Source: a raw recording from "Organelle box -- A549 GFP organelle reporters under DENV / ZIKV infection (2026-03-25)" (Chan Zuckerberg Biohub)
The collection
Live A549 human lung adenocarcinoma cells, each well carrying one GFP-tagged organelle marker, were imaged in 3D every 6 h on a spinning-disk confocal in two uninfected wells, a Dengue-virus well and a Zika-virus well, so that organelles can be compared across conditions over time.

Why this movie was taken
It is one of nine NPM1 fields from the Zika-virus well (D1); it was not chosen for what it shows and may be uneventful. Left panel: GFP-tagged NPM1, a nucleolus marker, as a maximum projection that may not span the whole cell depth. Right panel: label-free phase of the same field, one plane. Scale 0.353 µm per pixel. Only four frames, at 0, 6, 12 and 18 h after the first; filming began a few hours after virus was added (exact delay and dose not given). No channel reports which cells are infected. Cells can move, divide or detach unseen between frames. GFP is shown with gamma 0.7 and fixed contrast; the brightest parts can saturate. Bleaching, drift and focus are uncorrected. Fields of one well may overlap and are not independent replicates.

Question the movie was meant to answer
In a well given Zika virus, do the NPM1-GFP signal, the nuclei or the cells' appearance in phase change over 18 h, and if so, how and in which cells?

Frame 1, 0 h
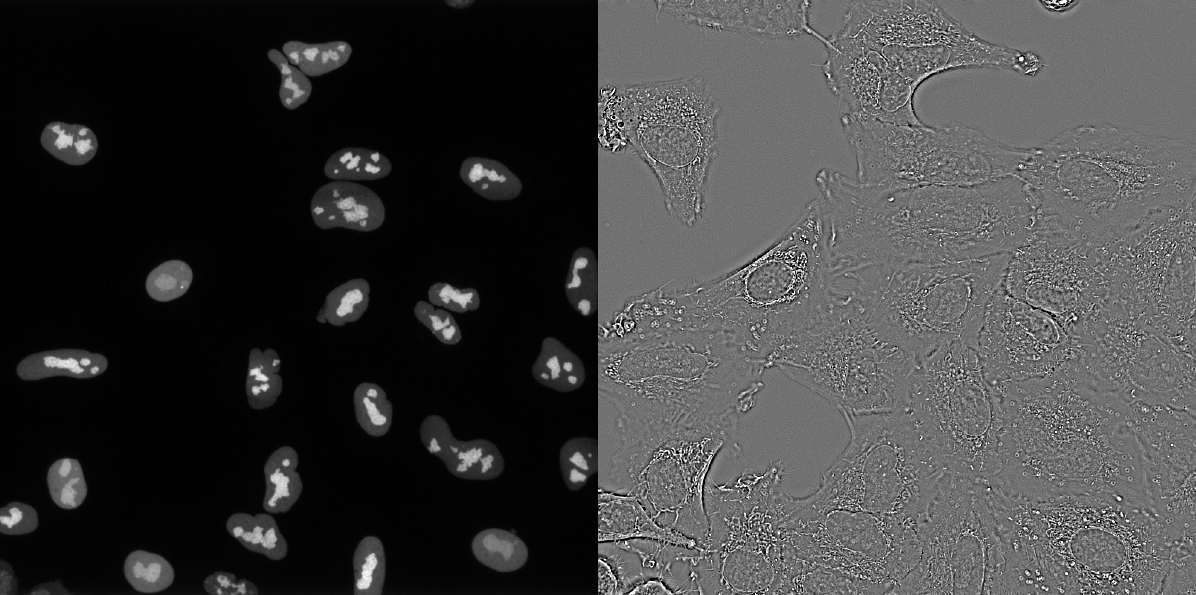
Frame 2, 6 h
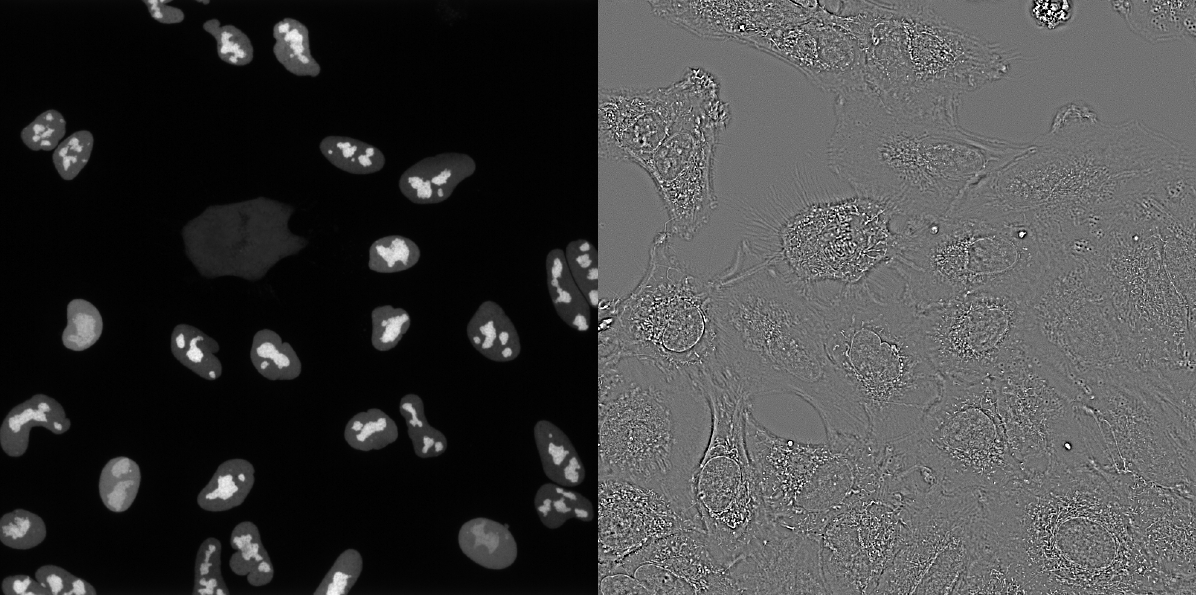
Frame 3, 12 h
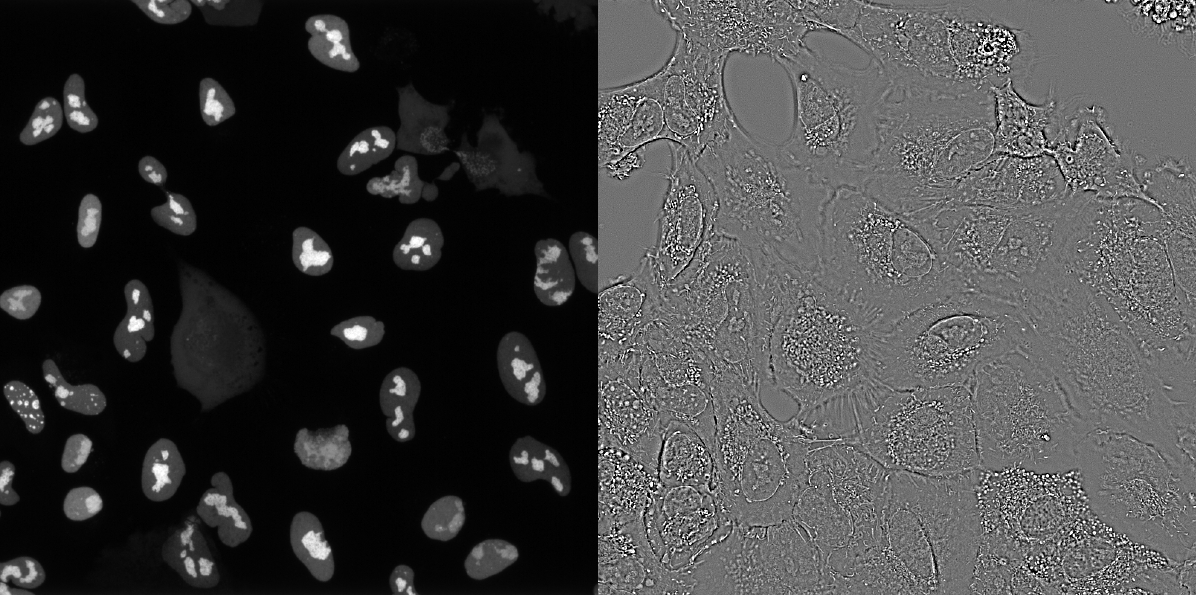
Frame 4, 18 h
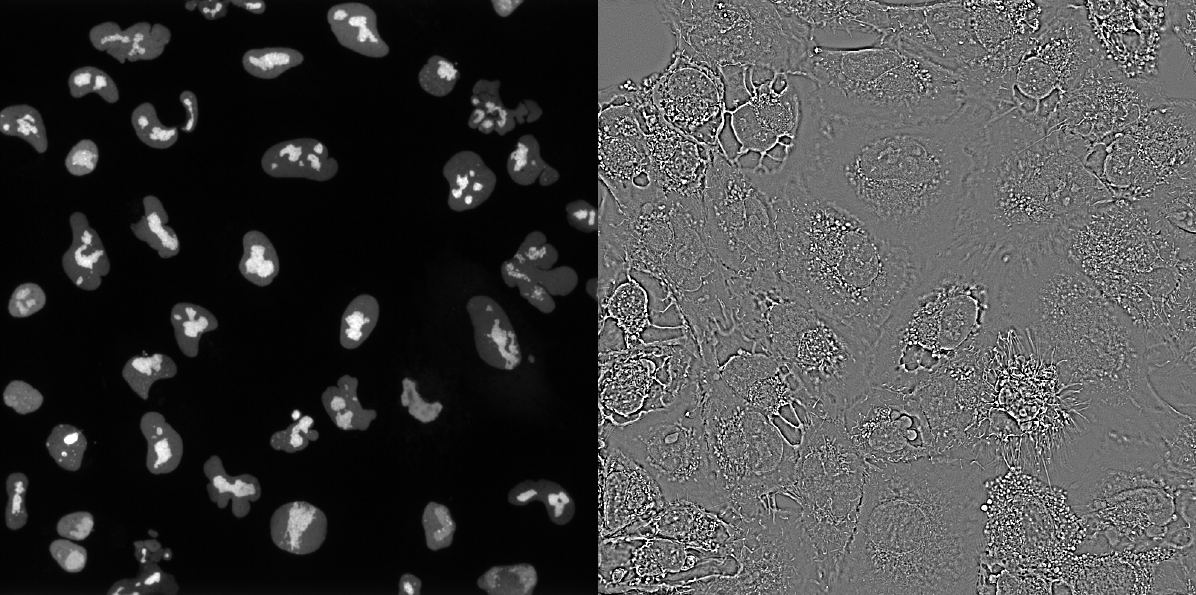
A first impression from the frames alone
Widespread late nuclear bending around cytoplasmic masses, mostly in nuclei that keep bright nucleoli. Many nuclei are indented, lobed or curved at 18 h, far more than earlier, yet most of these keep compact bright NPM1 nucleoli. The nuclei with raised nucleoplasmic NPM1 stay mostly oval. The two changes therefore seem to mark different cells or stages. In other work Zika virus bends the nucleus around an ER-derived replication compartment, so deformation without loss of nucleolar NPM1 could mean that mechanical remodelling comes without nucleolar stress. Cell contraction, crowding and faulty mitosis are alternatives, and there is no infection marker.

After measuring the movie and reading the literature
Nuclei bend late in the Zika-virus well
In three fields of one well given Zika virus, bent or lobed nuclei rose from 8 of 47 to 41 of 79 over 18 hours, and 11 of those 41 were cupped around a granular or rounded mass while keeping the nucleolar marker NPM1 in place, but no stain shows whether these cells are infected.

What cannot be tested comes first: no channel shows infection, ER or viral RNA, there is one Zika well, and single nuclei were not followed across the 6 h gaps.

The late bending is real in the pixels. Deformed nuclei rise in the main field from 2/19 to 17/35, and over three Zika fields from 8/47 to 41/79, while two uninfected fields stay at 5/22 and 10/40. The rise is clear in main and ZIKV_0 but not significant in ZIKV_8. Dengue rises too (3/21 to 12/29, p=0.06) and does not differ from Zika, so this is not Zika-specific. Without ZIKV_0 the Zika-uninfected difference is p=0.08, and at a looser shape cut-off it disappears. Counting nuclei also overstates certainty, since fields share one well.

Lobed nuclei are ordinary in A549 cells. The more particular picture is a nucleus cupped around a granular or rounded mass: 11/41 deformed Zika nuclei and 0/29 uninfected. The fair time-matched comparison is weaker, 11/41 against 0/10 (p=0.09), and 5/24 against 0/10 without the main field (p=0.29). Among all nuclei at 18 h it is 11/79 against 0/40 (p=0.015). Scoring was only partly blind, two of the 11 share one mass, and a texture measure did not support it.

Could the imaging make this? GFP is a maximum projection and phase a single plane. Overlapping nuclei can look lobed, a concavity can be hidden, and a mass can be missed or seem to fill a pocket at another depth. This can alter single nuclei, but the same projection was used in the uninfected wells, where no rise occurs. Saturation is at most 0.2% of GFP pixels. Cell rounding would change projected shape and may contribute.

The nearest known result makes a viral compartment the leading cause of the cupped class: in SNB19 cells a Zika viroplasm matures between 12 and 24 h and bends the nucleus into a bean; Dengue forms one more slowly. I give about 55% for the cupped nuclei. That the masses are viral, and that they do the bending, is inference.

The 11 nuclei with a mass keep nucleolar NPM1, at 0.94 of the uninfected ratio (0.82-1.24), unlike the 40% fall in rat neural progenitors. The claim that bending and raised nucleoplasmic NPM1 mark different cells is not supported (2/8 vs 15/27, p=0.23; pooled p=0.37).

The record has no analysis. Bending beside a viroplasm is known; retained NPM1 in A549 is the small new part, pending NS3 or dsRNA, ER and lamin staining.

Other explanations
1) Well or field variation on ordinary A549 lobulation and blebbing: 10/40 uninfected nuclei meet the criterion at 18 h, and the excess leans on ZIKV_0 and main; about 30% for the excess. 2) Crowding: median neighbours are 3-4 in all fields at 18 h; Zika is higher in both main neighbour bins (21/41 vs 4/23; 19/32 vs 5/15) and its logistic term stays positive (1.1, no interval computed); 10%. 3) Dying or contracting cells: #28 and the rounded cell of #9/#10 fit; median nuclear area falls in main (1773 to 1511 px) and ZIKV_0 (1723 to 1564) but not in ZIKV_8, pooled p=0.15; #25, #26 and #35 are in flatter cells; 20%. 4) Faulty mitosis: multilobed nuclei (#8, #20, ZIKV_8 rosette); a minority; 10%. 5) Non-viral perinuclear organelle cluster or vimentin cage (PMC11647624, abstract only): would give the same cupped picture; about 25% for the cupped class. 6) Projection or segmentation: see full report; about 5% for the whole rise, more for single nuclei. The percentages for 1-6 overlap, since several may act together.

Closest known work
Nearest: PMC8699624 (opened): Zika in SNB19 cells, fixed; mature perinuclear viroplasm in 23% of infected cells at 12 h and 79% at 24 h, nucleus 'typically distorted into a concave bean-like shape adjacent to the viroplasm'; DENV-2 forms a similar one, more slowly. Same: bean shape, timing, mass in the concavity. Differs: other cell line, ER and viral stains, no NPM1; the passages read give no nuclear-shape count against mock. PMC5709411 (opened): Zika lowers nucleoplasm-normalised nucleolar NPM1 by about 40% in rat neural progenitors; not seen in the 11 nuclei with masses here. PMC13517270 (opened): NS3 alone builds a similar compartment; no nucleolar readout in the passages read. PMC10754076 (opened): live Zika ER clusters converge into 50-300 square micron perinuclear compartments; no nuclear shape in the passages read. PMC5340982 (Cortese 2017): not in the open collection, not read. Left as new: retained nucleolar NPM1 beside the bend, in live A549 cells.

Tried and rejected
Segmentation without splitting touching nuclei counted clumps as deformed, so replaced; a few clumps remain in both arms. Phase texture of the concavity: Zika 0.95-1.18, uninfected 1.23-1.37, against the reading, but it also misses visible masses (#10: 42 vs 56), so it decides nothing. Solidity against NPM1 ratio: not significant in any field; solidity against nucleoplasmic level: rho 0.49 in main but 0.71 in uninfected 1_7, so not specific to virus. Low-ratio (<4) nuclei are already 5/19 at 0 h in main and occur in uninfected 1_7, so they are not a late Zika stage; these visibly dim-nucleolus nuclei also show that the ratio detects such cases. ZIKV_7, uninfected1_2 and uninfected2_7 were not opened (five-movie limit); DENV_0 has no GFP.

